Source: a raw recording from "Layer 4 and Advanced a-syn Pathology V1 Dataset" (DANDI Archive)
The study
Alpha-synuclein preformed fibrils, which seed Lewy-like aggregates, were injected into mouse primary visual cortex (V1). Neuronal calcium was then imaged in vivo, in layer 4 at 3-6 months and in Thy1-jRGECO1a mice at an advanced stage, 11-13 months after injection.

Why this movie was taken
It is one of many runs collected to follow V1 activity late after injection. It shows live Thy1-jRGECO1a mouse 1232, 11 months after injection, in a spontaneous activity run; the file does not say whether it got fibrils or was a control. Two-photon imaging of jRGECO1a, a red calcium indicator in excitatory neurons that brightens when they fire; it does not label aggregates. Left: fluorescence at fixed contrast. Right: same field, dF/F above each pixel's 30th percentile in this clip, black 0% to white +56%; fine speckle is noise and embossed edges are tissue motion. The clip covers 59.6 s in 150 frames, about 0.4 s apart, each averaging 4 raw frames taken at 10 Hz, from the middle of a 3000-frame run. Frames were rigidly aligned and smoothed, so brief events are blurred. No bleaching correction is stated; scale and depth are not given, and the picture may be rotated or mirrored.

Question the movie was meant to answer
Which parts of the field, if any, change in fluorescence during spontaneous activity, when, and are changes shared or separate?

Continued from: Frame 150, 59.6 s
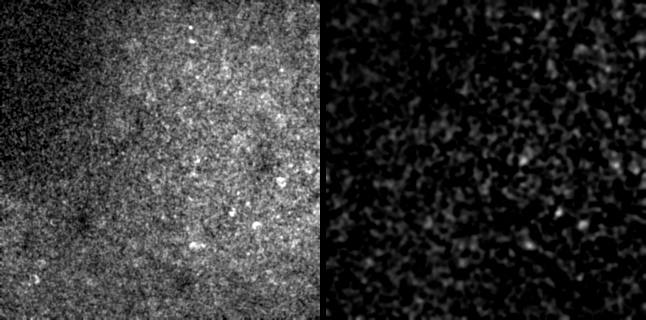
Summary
In this V1 field, jRGECO1a in excitatory neurons reports calcium that enters as they spike and is then cleared by pumps and buffers. In Thy1-jRGECO1a mice the signal halves in under 0.2 s (PMC6181368), so sites raised for seconds were probably still firing. The network alternated between sparse activity, with separate sites rising for about 0.4 to a few seconds, and field-wide rises. Neuropil rose by about 8% at 7.2 s, 5-8% at 17.2-17.6 s, 10-17% during a long bout from 34 to 41.6 s, and 7-12% at 52.4-52.8 s, with lesser lifts near 13 and 22 s. In the long bout the bright cell stayed raised while its neighbours and other cells took turns. From 43 to 51 s the whole field was about 6% dimmer than before that bout. Bodies that came and went with the broad rises, and a point-like landmark that faded, show that the brain probably moved in depth, so many individual onsets mix calcium with focus.

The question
The movie answers partly. Shared changes are field-wide, strongest in the well-lit tissue and weaker but present in the dim flank's fluorescence. The largest is 34-41.6 s; the one at 17.2-17.6 s is least affected by displacement. At 8.4 s the neuropil had nearly recovered while the tissue was still displaced, and at 41 s it was raised after much of the return, so depth alone does not explain the rises. Separate changes are best seen while the landmark is steady: the far-tissue site at 24.4-24.8 s, single bodies at 28.4-29.2, 30.0-30.4 and 33.2 s, and the body bordering the dim flank at 42.4-46 and 47.6-49 s. Spike synchrony is unproven. With unknown treatment and invisible aggregates, nothing here can be attributed to alpha-synuclein.

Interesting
1. Broad rises coincide with brain displacement. Many of the same structures reappear at each rise, so the brain may return to a similar position, the same cells may be recruited, or both. Arousal or locomotion could drive movement and V1 firing together. I am fairly sure of the shift, unsure of its cause; running and pupil records, fast multiplane imaging and a calcium-insensitive marker would test it.

2. After the long bout the field stays dim for about 8 s, then recovers, so simple bleaching is unlikely. Similar dips follow broad rises in another run of this mouse and in another mouse. Reduced firing, vessel dilation (PMC12119086) or slow depth change could cause it; simultaneous vessel imaging would separate them.

3. Cells near the field border rise at 50.4-51.2 s, before the neuropil peaks at 52.4-52.8 s and mostly before the displacement. A local group may be active before broader input arrives. Confidence is low; repeated bouts imaged in volume would test it.

4. The point-like spot in the upper tissue shows no clear calcium rise and fades at most broad rises, almost vanishing at 36.8 s. It may be lysosomal indicator, known in these mouse lines (PMC6181368), or lipofuscin in an ageing brain. Its identity is a guess; spectral imaging and LAMP1 staining could identify it.

